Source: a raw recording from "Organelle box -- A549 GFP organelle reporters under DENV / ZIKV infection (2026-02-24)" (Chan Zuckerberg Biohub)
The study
Live A549 human lung adenocarcinoma cells, each well carrying one GFP-tagged organelle marker, are imaged in 3D every 6 h on a spinning-disk confocal, in two uninfected replicate wells and in wells given dengue or Zika virus.

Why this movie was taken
It is one field of nine from the Zika well (D1) with the MAP4 marker; the collection allows comparison with dengue (C1) and uninfected (A1, B1) wells. It was not chosen for what it shows and may be uneventful. Left: GFP-tagged MAP4, a microtubule marker, as the archive's maximum projection, which may not span the whole cell depth; gamma 0.7, fixed contrast, bright parts can saturate. Right: label-free phase, one plane, same field. No channel reports which cells are infected. Scale 0.352 µm per pixel. Only 4 frames, at 0, 6, 12 and 18 h after the first; filming began a few hours after virus addition (exact time and dose not given). Cells can move, divide or detach unseen between frames. Bleaching, drift and focus are uncorrected. Fields of one well may overlap and are not independent replicates.

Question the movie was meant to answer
Do the MAP4-marked microtubules, or the shape, number and position of the cells, change over 18 h in a Zika-exposed well, and if so, how?

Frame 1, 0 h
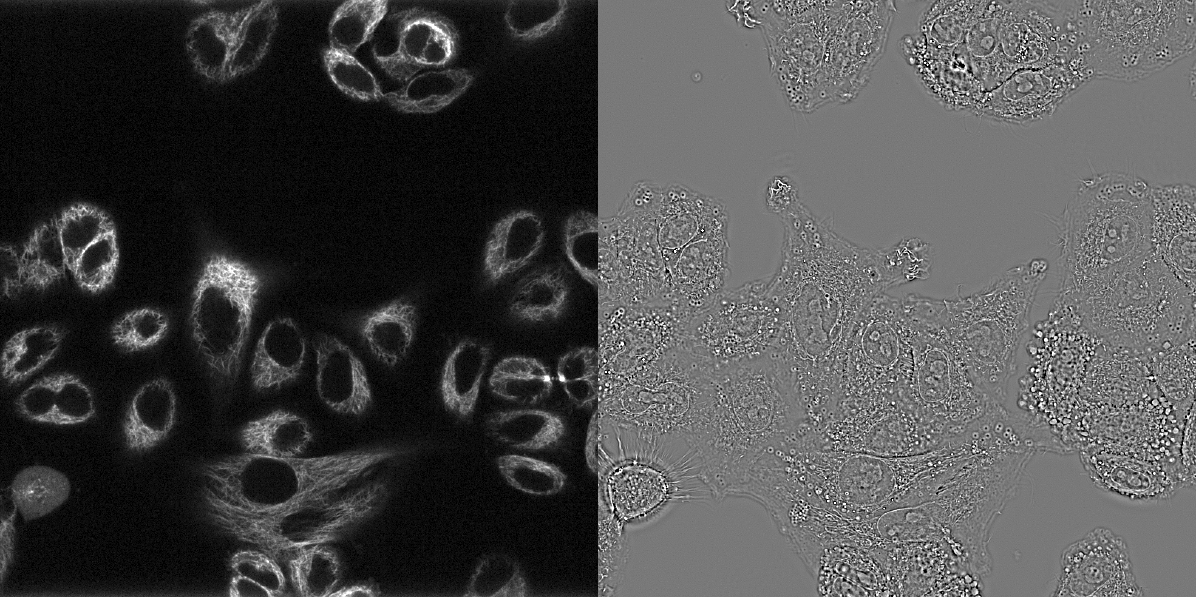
These A549 lung carcinoma cells are held in shape by microtubules, dynamic tubulin polymers that position organelles, carry vesicles and build the mitotic spindle. MAP4 binds along the microtubule wall and stabilises it, so GFP-MAP4 reports the polymer network. Zika virus replicates on ER membranes. In other work, including in A549 cells, its replication sites gather on one side of the nucleus at the centrosome and become caged by microtubules and vimentin (PMC13288479). The experiment asks whether anything similar, or cell loss, develops here over 18 h.

A few hours after virus addition, the cells sit in cohesive, spread islands with bare substrate between them. Filaments wrap each dark, MAP4-free nucleus and are often denser on one side, probably around the centrosome and Golgi, while a broadly spread cell near the bottom carries long, roughly parallel arrays. At left, one nucleus is already pinched into a dumbbell. Phase shows cytoplasm extending well beyond the MAP4 signal; the projection may miss thin cell margins, so this does not prove that they lack microtubules. The population is cycling: two cells at the right are joined by a pair of intense MAP4 spots about 5 µm apart with a dark gap between, the pattern of a late cytokinetic bridge. A rounded cell at lower left, with retraction fibres and mostly diffuse MAP4, may be entering mitosis or detaching. Perinuclear asymmetry or a misshapen nucleus this early cannot be assigned to infection; uninfected cells of this experiment show both.

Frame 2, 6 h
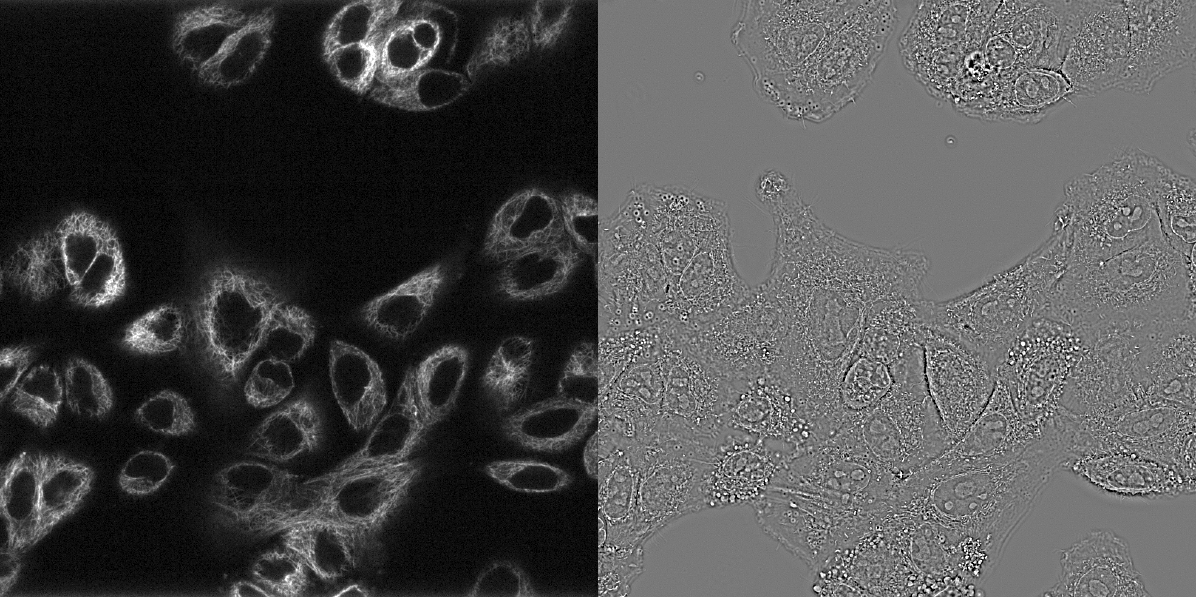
The cells are still migrating, spreading and apparently dividing, with no sign of collapse 6 h on. The central and right-hand islands have closed the bare gap between them, and phase now shows continuous cytoplasm there. The paired MAP4 spots at the right-hand junction are gone, as expected if abscission cut the bridge and its microtubule bundle was dismantled. The rounded lower-left cell has also gone, and two adjoining, spread cells now lie near its place. They could be its daughters, but a filament-bearing neighbour already touched the rounded cell at 0 h, so one of them may be that neighbour. Either way nothing there looks like a detached remnant, and mitosis or simple respreading fits better than loss.

Microtubules remain filamentous, and the broadly spread cells still carry long arrays, now reoriented as the cells moved. In a few cells, including one in the central island and one at lower left, filaments fill a pocket beside a strongly indented nucleus. A viral cage could look like this, but so could an ordinary centrosome–Golgi region, and with similar asymmetry present at 0 h it is not evidence of infection.

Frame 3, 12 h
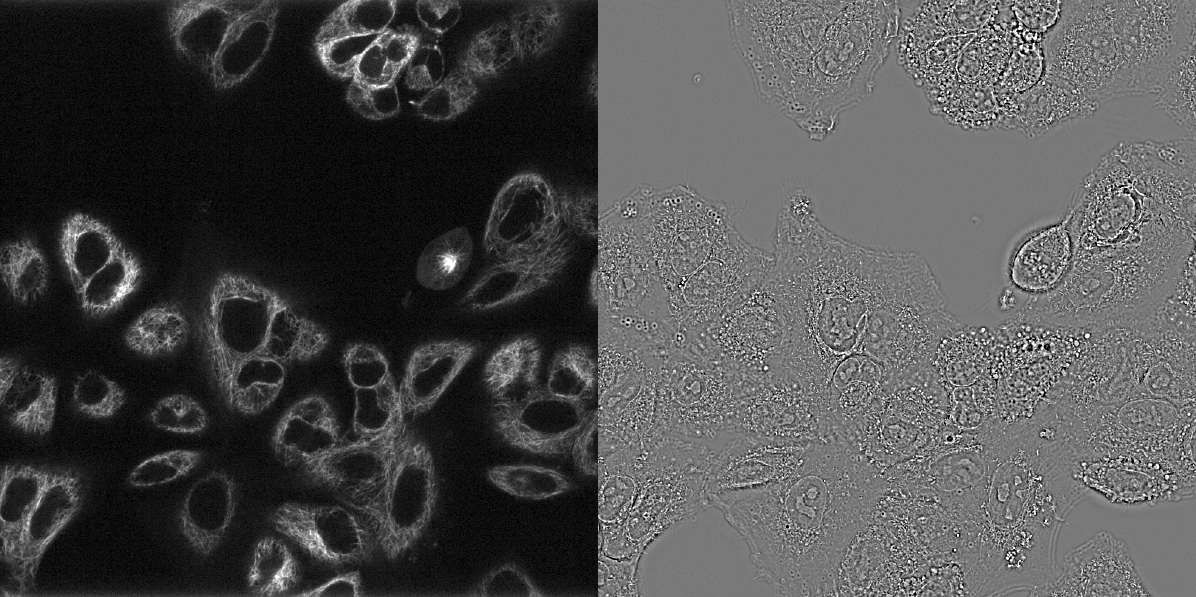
Division is now visible in two islands. One cell at the edge of the right-hand island has entered mitosis: it has rounded up, its interphase network has gone, and MAP4 is split between a diffuse cytoplasmic pool and an intense focus with radiating fibres. In other cells, mitotic kinases phosphorylate MAP4 and weaken its microtubule stabilisation as the array is rebuilt into a spindle. Only one off-centre focus shows, so this could be an early spindle, one viewed end-on or a monopolar one; an abnormal spindle cannot be claimed. In the upper island, two compact, facing cells, each with a wedge of MAP4 beside a dark nuclear space, are joined by MAP4 spots about 6 µm apart, probably sisters late in cytokinesis.

Elsewhere the filaments persist, but more central cells now have indented nuclei. The kidney-shaped nucleus in the central island, identified by its nucleoli in phase, has a sharper MAP4 line along its concave side, and its filament-filled pocket has lasted since 6 h. In Zika-infected astrocytoma cells the nucleus does turn bean-shaped beside the replication compartment (PMC8699624), but crowding or a centrosome–Golgi region can do the same, and uninfected cells here also have indented nuclei. The upper island is more compact, with coarser phase texture, in part because recently divided cells are still thick; crowding or stress may add to it.

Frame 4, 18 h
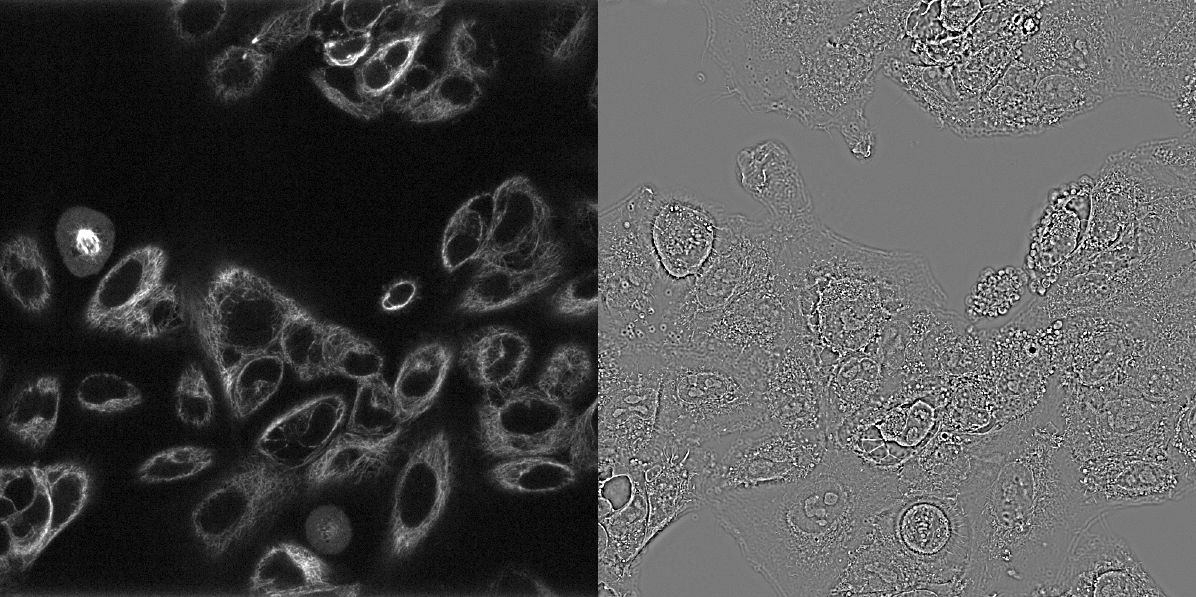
Some cells are now probably filling with large vacuoles, the clearest structural change so far. In the cell below the kidney-nucleus cell, MAP4 filaments form a rim and thin strands between several dark spaces; phase shows its nucleus and granular cytoplasm drawn into one refractile mass, with smooth-walled compartments beside it. At lower left a smooth compartment about 11 by 12 µm has appeared beside a nucleus, and a blebbing cell at the edge of the right-hand island holds another. The microtubules are probably being displaced rather than lost. In other cell types Zika swells ER into such vacuoles (PMC7697661), but endocytic vacuoles, stress, one cell engulfing another or trapped gaps between cells could look similar. Bright MAP4 rings in the upper island are less clear.

The kidney-nucleus cell's pocket now holds a small star-like focus, probably its centrosome. This does not separate the explanations, because a mature Zika compartment forms around the centrosome, with a microtubule cluster at its core (PMC8699624).

Cells still divide: one at upper left has a dense spindle, a rounded cell near the bottom has a metaphase-like bar in phase with weak MAP4, and paired MAP4 spots near the top suggest a late bridge. The earlier mitotic cell is gone. A shrunken, blebbed body with a tight MAP4 ring, probably dying, and the blebbing vacuolated cell lie on either side of its place. They may be its daughters, but their parentage is unknown.

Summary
Microtubules shape these A549 cells, position their organelles and are rebuilt into a spindle at division; GFP-MAP4 reports the network by binding its polymers. At 0 h most cells have filament arrays around a MAP4-free nucleus, and one pair appears to be finishing cytokinesis. By 6 h the bridge signal is gone, the central and right-hand islands have merged, and a formerly rounded cell has divided or respread. At 12 h a cell rounds up and swaps its interphase array for a bright MAP4 focus, a probable sister pair in the upper island is still bridged, and more nuclei look indented. At 18 h two more cells are in mitosis, and in about three others MAP4 filaments run around and between smooth-walled compartments, probably vacuoles. One shrunken, blebbed body suggests a death. Overall the network is remodelled rather than lost. Zika replicates on ER and can drive cytoskeletal rearrangement (PMC8699624, PMC13288479) and vacuolation (PMC7697661) in other experiments, but which of these cells are infected is unknown.

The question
Partly. Microtubules do change: they reorganise during mitosis and cytokinesis and, in a minority of cells, are pushed into rims and strands around probable vacuoles, clear only at 18 h. Most cells keep filamentous networks at every time, and no definite cage or general depolymerisation is evident; the mean MAP4 signal where filaments lie falls by about 16%, within the 8–14% of three uninfected fields or slightly beyond, so bleaching may explain most of it. Cells migrate and close a gap by 6 h, and some round up at 0, 12 and 18 h. There is no mass loss: cells cover about 71% of the field at 0 h and 83% at 18 h, while the three uninfected fields rise from 62–76% to 81–98%. Those fields also show indented nuclei, one-sided MAP4, paired nuclei, mitoses and blebbing, so none of these marks infection. I saw no comparable vacuolated cell in them at 18 h, but one had a smooth pocket between rounded cells at 12 h, and this was a check by eye of few fields. The movie cannot attribute any change to Zika without infection staining.

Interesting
1. Probable vacuoles partition the MAP4 network below the kidney-nucleus cell, at lower left and in a blebbing cell of the right-hand island at 18 h. This could be ER swelling, endocytic vacuolation, stress, cell engulfment or trapped gaps between cells. I am fairly confident of the compartments, not their origin. Test: count vacuolated cells blind across all wells, with ER, lysosome and membrane markers and viral-antigen staining.

2. The kidney-shaped nucleus keeps a filament-filled pocket from 6 h, with a star-like MAP4 focus there at 18 h. In Zika-infected astrocytoma cells a bean-shaped nucleus faces a compartment built around the centrosome, with microtubules at its core and surface (PMC8699624). An ordinary centrosome–Golgi region would look the same without viral staining, and uninfected cells here also have indented nuclei; confidence in infection is low. Test: stain double-stranded RNA, ER and centrosome in this marker line.

3. The upper island has a bright MAP4 ring around paired dark spaces at every time, probably in the same cell or pair. At 6 h phase shows a nucleus-like outline in each, so two nuclei, in one cell or two pressed together, fit better than early vacuolation; confidence is moderate. At upper left, a similar pair shares a MAP4 outline from 0 to 12 h, with a boundary between them, and at 18 h a mitotic cell sits there beside an interphase neighbour. Those were probably two adherent cells, since nuclei sharing cytoplasm usually enter mitosis together. Test: 10-minute 3D imaging with nuclear and membrane labels.

